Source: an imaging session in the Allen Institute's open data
# One film changes which inhibitory cells are at work in mouse visual cortex

Twenty-six minutes into a long programme of films, the balance of inhibition in one mouse's primary visual cortex shifted. More than four in ten of the recorded inhibitory neurons became quieter, most of all near the top of the cortex. About one in ten, nearly all below the outermost layer, became more active. The new arrangement held for 27 minutes, while a single film played over and over, and reversed when other films returned.

This looks like a circuit getting used to something. Yet most of the change was there on the first showing, before the film had been repeated. The same cells also revealed two faster events. Tiny movements of the body excited nearly all of them, and most fell quiet during one-second bursts of a 4–5 Hz rhythm.

## The circuit and the experiment

Cortical inhibition comes from several families of cells. Parvalbumin (PV) cells inhibit the cell bodies of excitatory neurons. Somatostatin (SST) cells inhibit their dendrites, and also inhibit other inhibitory cells. VIP cells mainly inhibit SST cells. Layer 1, the outermost layer, has its own inhibitory cells, many marked by the gene Ndnf, which act on the dendritic tips where feedback from other areas arrives. Which family is active therefore helps decide which inputs an excitatory neuron can hear.

In this five-month-old male mouse, inhibitory neurons of all families carried the fast calcium indicator jGCaMP8s. A two-photon microscope followed eight planes, each 400 µm across, from 40 to 316 µm deep, about 11 times a second. They run from layer 1 to roughly the bottom of layer 2/3. The account rests on 368 cell bodies, leaving out dim cells, cells at the image border and cells seen twice. Nothing identifies their families, so every family name attached to them below is a guess. Unless stated otherwise, percentage changes refer to fluorescence, an indirect measure of firing.

The mouse watched passively for 76 minutes, head fixed, on a running wheel. It saw 28 films once each, then one 81-second film 20 times in a row (the loop), then 27 more films once each. The films were not available for inspection, and the session's records do not say whether the mouse had seen any of them before. The visual responses showed that the logged film times were two seconds early, and times here allow for that.

The mouse never really ran. It advanced 1.3 metres in the whole session, but it fidgeted often, rocking the wheel about 17% of the time.

## 1. The loop turns 158 cells down and 41 up

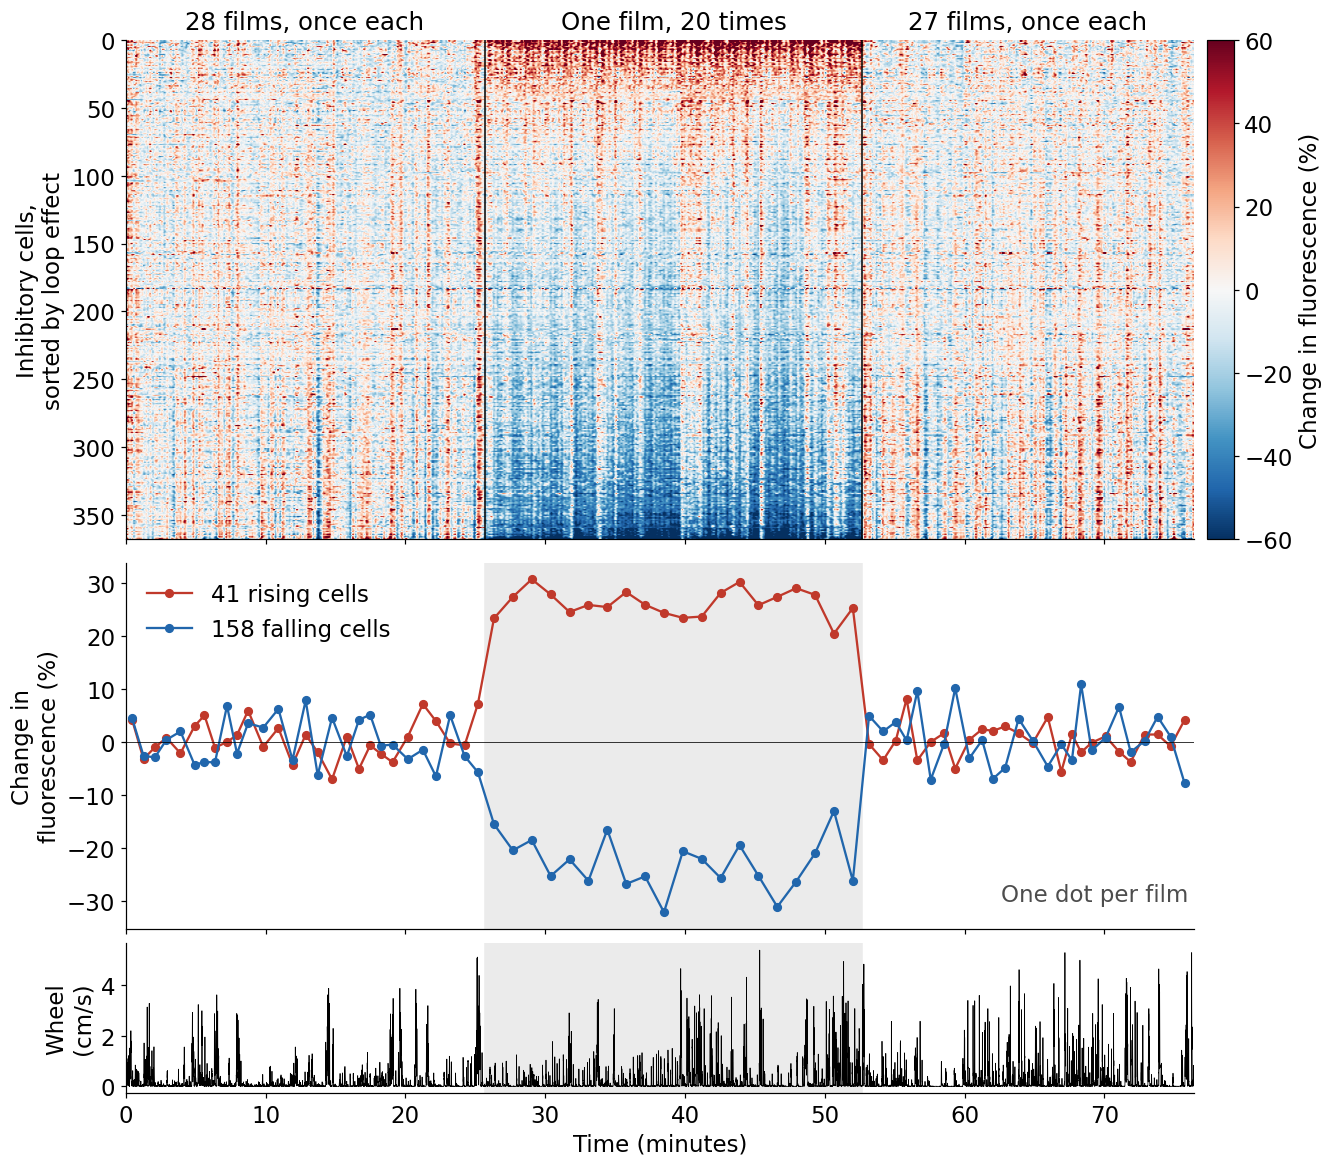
Each row of the top panel is a cell, with slow drift removed. The middle panel follows two groups film by film, allowing also for movement. During the loop, 158 cells (43%) fell significantly and by more than a tenth, with a median fall of 20%. Another 41 cells (11%) rose by the same standard, with a median rise of 24%. The extremes reached 64% in each direction. I will call these the falling and rising cells, although they are the two ends of a continuous range. Across all cells the median change was a fall of 9%.

Drift is the obvious rival, because the typical cell's brightness changed by nearly half over the session, probably from shifting focus and bleaching. But drift would not step in and out with the film. The step each cell took on entering the loop predicted the step back that it took 27 minutes later (correlation 0.80). Sham boundaries among the other films usually gave no positive correlation, and at most about 0.4.

Movement does not explain it either. The mouse moved for 17.6% of the loop and 17.1% of the other films, and in periods of stillness the two groups still changed by −21% and +23%. Nor did the rise leak in from the neuropil, the mesh of labelled fibres around the cell bodies. The neuropil around the rising cells dimmed by 3% as they brightened. Pupil size was not available, so a change in alertness without movement remains possible.

The cortex thus seems able to hold a different mixture of inhibition for as long as a particular input lasts. A likely basis is that different inhibitory families draw on different sources of excitation, which this film engages unequally.

## 2. Most of the change comes before any repetition

Other work makes familiarity a tempting explanation. As a grating becomes familiar over days, SST cells in layer 4 respond more and PV cells less (Hayden et al., 2021). VIP cells are driven by novel images and suppressed by familiar ones (Garrett et al., 2020).

Here, however, the rising cells were already up by 23% on the first showing, against 26% on the other nineteen. The falling cells were already down by 15%, against 23% later, and their shortfall lay almost wholly in the first half-minute. The pattern across all cells on the first showing matched the later pattern with a correlation of 0.89. Neither group showed a significant trend over the 20 showings. Habituation may have deepened the fall early on, but repeating the film did not create it.

Something similar appeared once outside the loop. About 45 seconds before it began, the rising cells stood 45% above their usual level and the falling cells 24% below theirs for some six seconds. This was the only time in 49 minutes of other films that the gap between the groups reached its typical size in the loop. It may have been a different state, however. The falling cells had already sunk during a spell of stillness, and the rising cells jumped a second before a long bout of movement.

The loop's state ended quickly. When the next film began, the falling cells regained their usual level within a second. The mouse also broke into ten seconds of movement, its strongest reaction to any of 72 film starts, so that first second mixes vision with arousal. In motionless moments over the rest of that film, both groups were within a few percent of their usual levels.

My preferred guess is that the looped footage differs physically from most of the rest, perhaps in contrast or in how much of the screen is filled with structure. SST cells prefer strong, high-contrast stimuli and VIP cells weak ones (Millman et al., 2020), so stronger footage could produce such a handover at once. The alternative is that the mouse recognised the film from an earlier day. This session cannot separate the two.

## 3. The two groups differ in depth and in what drives them

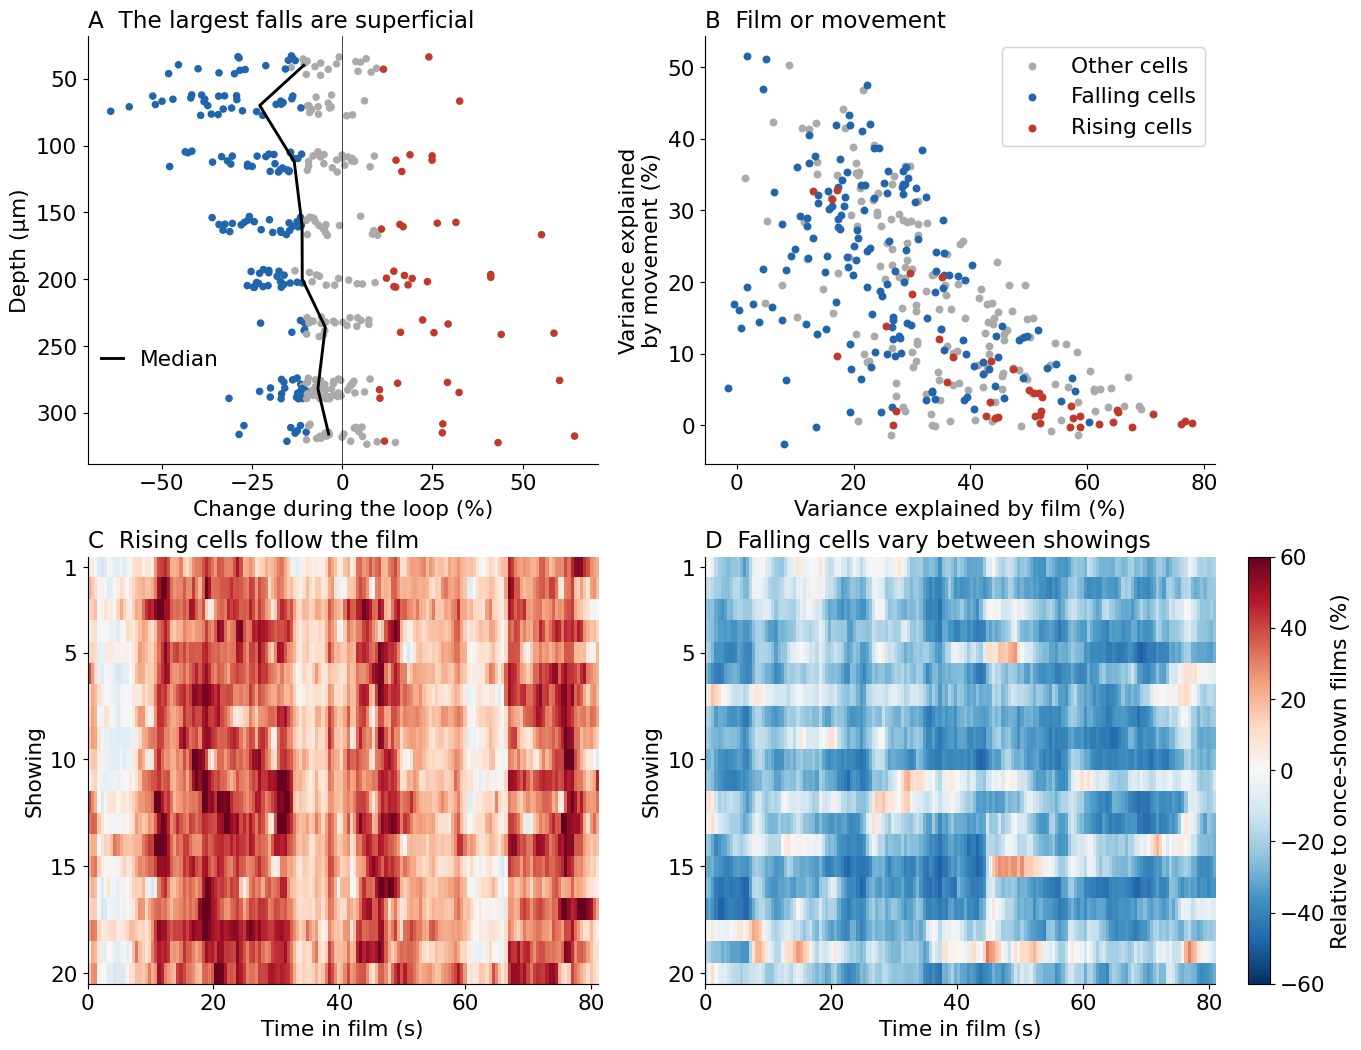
The largest falls were superficial (panel A). At 70 µm, in layer 1, 31 of 46 cells fell and only one rose, and the median cell lost about a fifth. At 236–316 µm only a quarter of cells fell, and the median loss in each plane was 4–7%. Of the 39 cells that lost more than 30%, 38 lay at 160 µm or above. The gradient was not perfectly orderly, since the topmost plane lost only 11%. Rising cells made up 4% of the top two planes and 13% of the rest. The change showed no gradient sideways across the cortex.

The rising cells were faithful reporters of the screen (panels B and C). Their response on other showings predicted a median 51% of the variance in their activity during the loop, while wheel movement predicted only 2%. The falling cells divided their allegiance, with 24% predicted by the film and 21% by movement. Their activity varied in long streaks from one showing to the next (panel D). The rising cells kept their advantage after allowing for depth and signal quality.

Depth mattered across the whole population as well. At 40–112 µm the film predicted 24% of variance and movement 19%. At 236–316 µm the figures were 37% and 9%.

These profiles suggest identities. The rising cells resemble SST cells, which pool the activity of nearby excitatory neurons and so track the image. The strongly falling cells resemble layer 1 and VIP cells, many of which follow behavioural state (Bugeon et al., 2022). If so, the loop shifted control of excitatory dendrites towards cells that report local visual activity.

## 4. The groups are not a simple seesaw, though one cell behaves like one

The simplest mechanism would be for the rising cells to inhibit the falling cells directly. Suitable wiring exists: in auditory cortex, SST cells strongly inhibit the Ndnf cells of layer 1 (Abs et al., 2018).

The second-by-second activity argues against this as the whole story. Within the looped film the two groups tended to go up and down together (correlation +0.42), as they did more weakly in the other films (+0.22). Between the second and seventh seconds of the looped film, the rising cells dropped right back to their ordinary level. The falling cells were not released, and stayed 28% below theirs. Shared visual excitation could hide some mutual inhibition, but the falling cells probably also lose an excitatory drive or are held down by something slower.

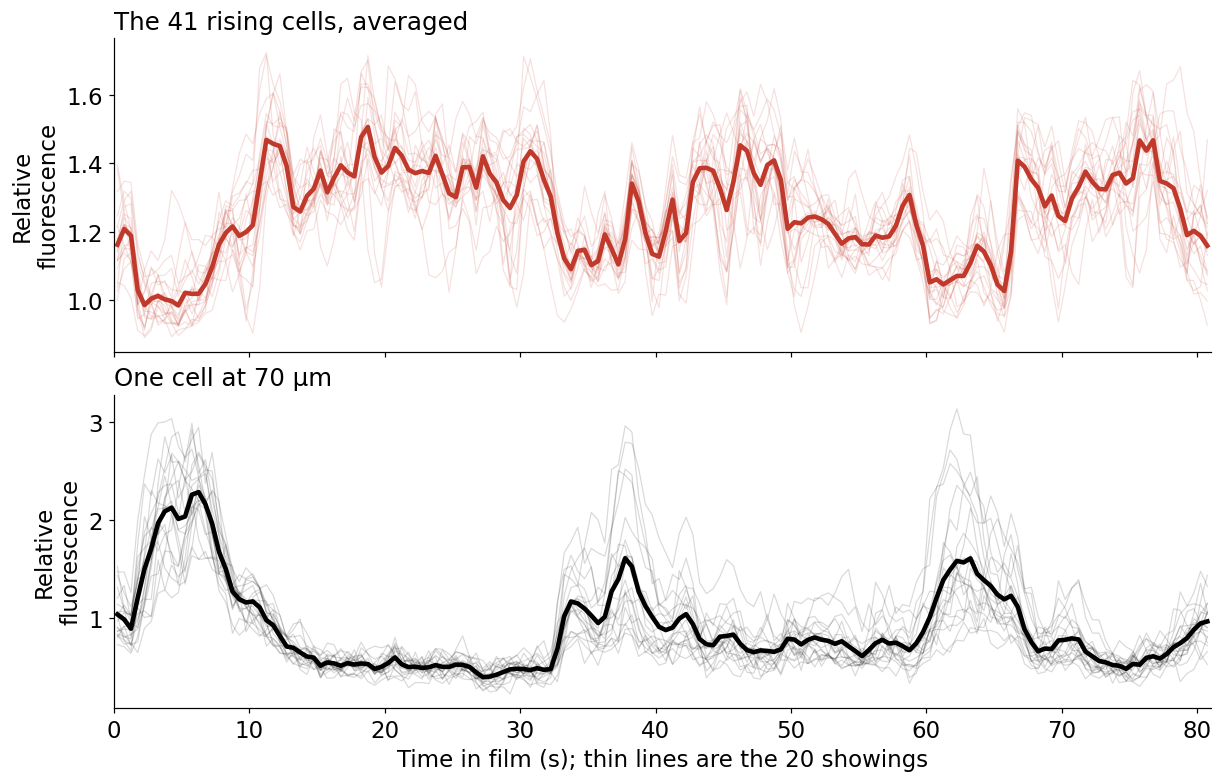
One cell at 70 µm did behave as a seesaw predicts, and it was the fourth most reliable cell in the recording. Its response to the film was close to a mirror image of the rising cells' response (correlation −0.76). It came on in their three main lulls and stayed flat through their long plateau. It was about four times brighter in the first lull than on the plateau, and the difference had the same sign on all 20 showings. A handful of other cells showed consistent but weaker mirroring.

This could be a layer 1 cell released whenever SST inhibition lifts. However, it did not oppose the rising cells during the other films (−0.05), or in its fluctuations from showing to showing (+0.07). It may simply prefer the scenes that they do not.

## 5. A fidget excites almost every cell

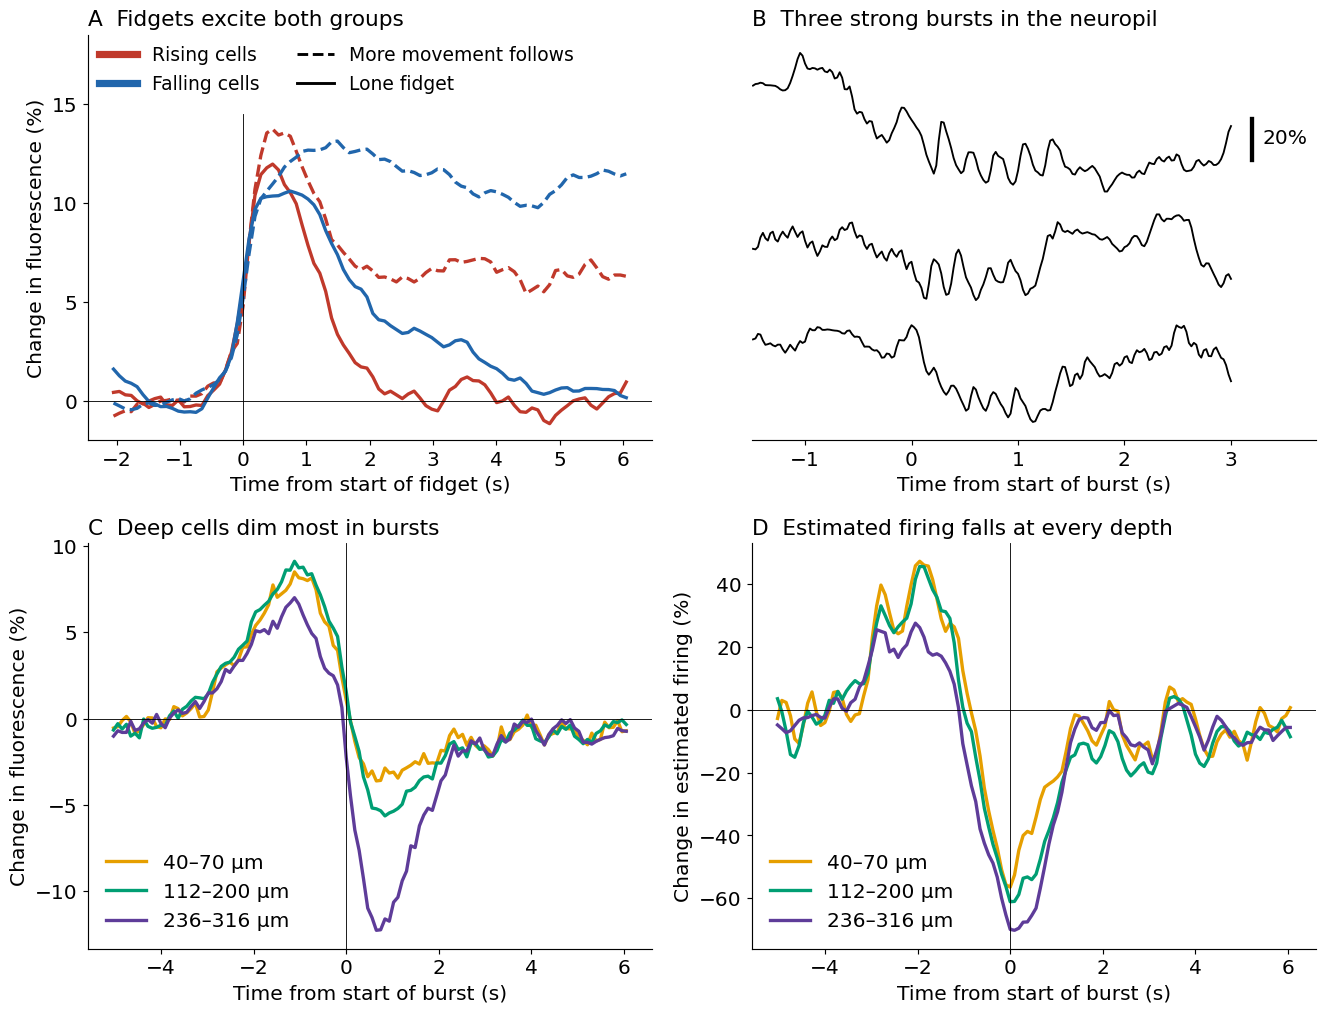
The mouse began 288 small movements after at least four seconds of rest. Their median peak speed was only 0.9 cm per second. Even so, 344 of the 368 cells (93%) brightened significantly, and the median cell gained 12%. With the neuropil subtracted, the response was largest at 40 µm, at 19%, compared with 11–13% from 112 µm down.

Rising and falling cells responded about equally at first, and what followed depended on the mouse (panel A). A little under half of the fidgets were lone ones, over within two seconds, and both groups were almost back to rest three to six seconds after they began. When more movement followed, the falling cells held 89% of their initial response over that period, and the rising cells only 57%. The falling cells thus follow sustained restlessness more closely, which helps explain why movement accounts for more of their activity. The loop did not disconnect them from the body, since their response to a fidget was nearly as large inside it as outside.

Displacement of the brain should brighten some cells and dim others, whereas this response had almost a single sign and survived complete subtraction of the neuropil. Three cells appeared to be suppressed by fidgets, but none dimmed in its raw signal, so I do not count them as established.

Running is known to excite several inhibitory families during visual stimulation (Dipoppa et al., 2018). This mouse shows that a shuffle on the spot is enough. A plausible mechanism is a brief, shared surge of excitation, joined during longer bouts by neuromodulation, such as acetylcholine acting on superficial cells. Eye movements accompanying the fidgets, or slower calcium clearance in the falling cells, could also contribute.

## 6. Most cells fall quiet in bursts of a 4–5 Hz rhythm

About once a minute, the inhibitory neuropil broke into a rhythm (panel B of the same figure). Because the planes were scanned in four successive pairs, together they sampled it 43 times a second, fast enough to resolve the cycles. There were 85 clear bursts, with a median length of 1.0 second and a median frequency of 4.4 Hz. Half lay between 4.1 and 4.7 Hz. Stricter or looser definitions gave between 42 and 148 bursts.

Bursts belonged to stillness, often the stillness just after a fidget. The mouse was moving in the midst of only one, where chance predicts about 15. Yet it had moved in the three seconds before 59% of bursts, against 37% of still moments in general. Of 114 cell bodies that measurably followed the cycles after neuropil subtraction, 112 did so in step with the neuropil, which is hard to explain by vibration of the tissue.

On average, a burst followed a swell of activity, much of it tied to those fidgets, and came with a dip that lasted about two seconds (panel C). In all, 220 cells (60%) dimmed significantly, by a median of 13%, while 50 that had brightened in the swell remained bright. The median dip grew with depth, from 3% at 40 µm to about 12% at 282–316 µm, the reverse of the loop's gradient. The rising cells lost 12% and the falling cells only 4%. The pattern across cells was similar inside and outside the loop (correlation 0.81).

Lingering calcium probably hides much of the superficial dip. Firing estimated from the calcium signals fell at every depth, reaching 56% below its earlier level in the top two planes and 70% below in the bottom three (panel D).

The film influenced when bursts came. Half of the 38 bursts in the loop fell within one 12-second stretch of the film, about twice what chance would put in the busiest stretch. Flicker in the footage may contribute, but the waveform shared across showings accounted for only 17% of the variance in a typical burst. Bursts were not clearly more frequent in the loop than outside it, at 1.4 against 1.0 per minute.

These events resemble the 3–5 Hz oscillation of awake mouse visual cortex, which reduces neurons' responsiveness (Einstein et al., 2017) and has been tied to the circuit between thalamus and cortex (Nestvogel and McCormick, 2022). No electrical recording confirms that identity here. If it holds, my guess is that steady thalamic drive breaks into pulses separated by silence as a moment of arousal fades. Cells at every depth would then lose excitation, and the most visual ones somewhat more.

## 7. No cell ignores the film

A search for unresponsive cells came up empty. All 368 followed the looped film more consistently than time-shifted versions of their own activity did, even with the neuropil fully subtracted. For the median cell, one showing correlated at 0.60 with the average of the others. The only apparent exception lay at the image border, slid out of view and was excluded. Cells that never fired might not have been detected at all, so the statement applies to visibly active cells.

The cells had much in common, with three shared time courses accounting for 55% of the variance in their average responses. They were nevertheless varied enough to specify the moment. From a single showing, the population identified the correct half-second of the film, out of 162, on 71% of occasions. It did about as well on the last showing as on the first (68% and 63%). Inhibitory cells are thought to pool input from many excitatory neighbours, which would explain why each responds to something. Their pools evidently differ enough to preserve much detail.

## What the session adds up to

In this one mouse, three influences moved the inhibitory population in three ways. Fidgets raised nearly all of it for seconds. In rhythmic bursts most of it fell for a second or two, the deeper cells furthest. One film lowered much of its superficial part and raised a small, strongly visual minority for 27 minutes.

The last effect would pass for habituation in any simple comparison of repeated and unrepeated films, and only its presence on the first showing gives it away. Looping different footage, with the mouse's viewing history known and the cells' families identified, would show whether the handover reflects what is on the screen or what the animal remembers.

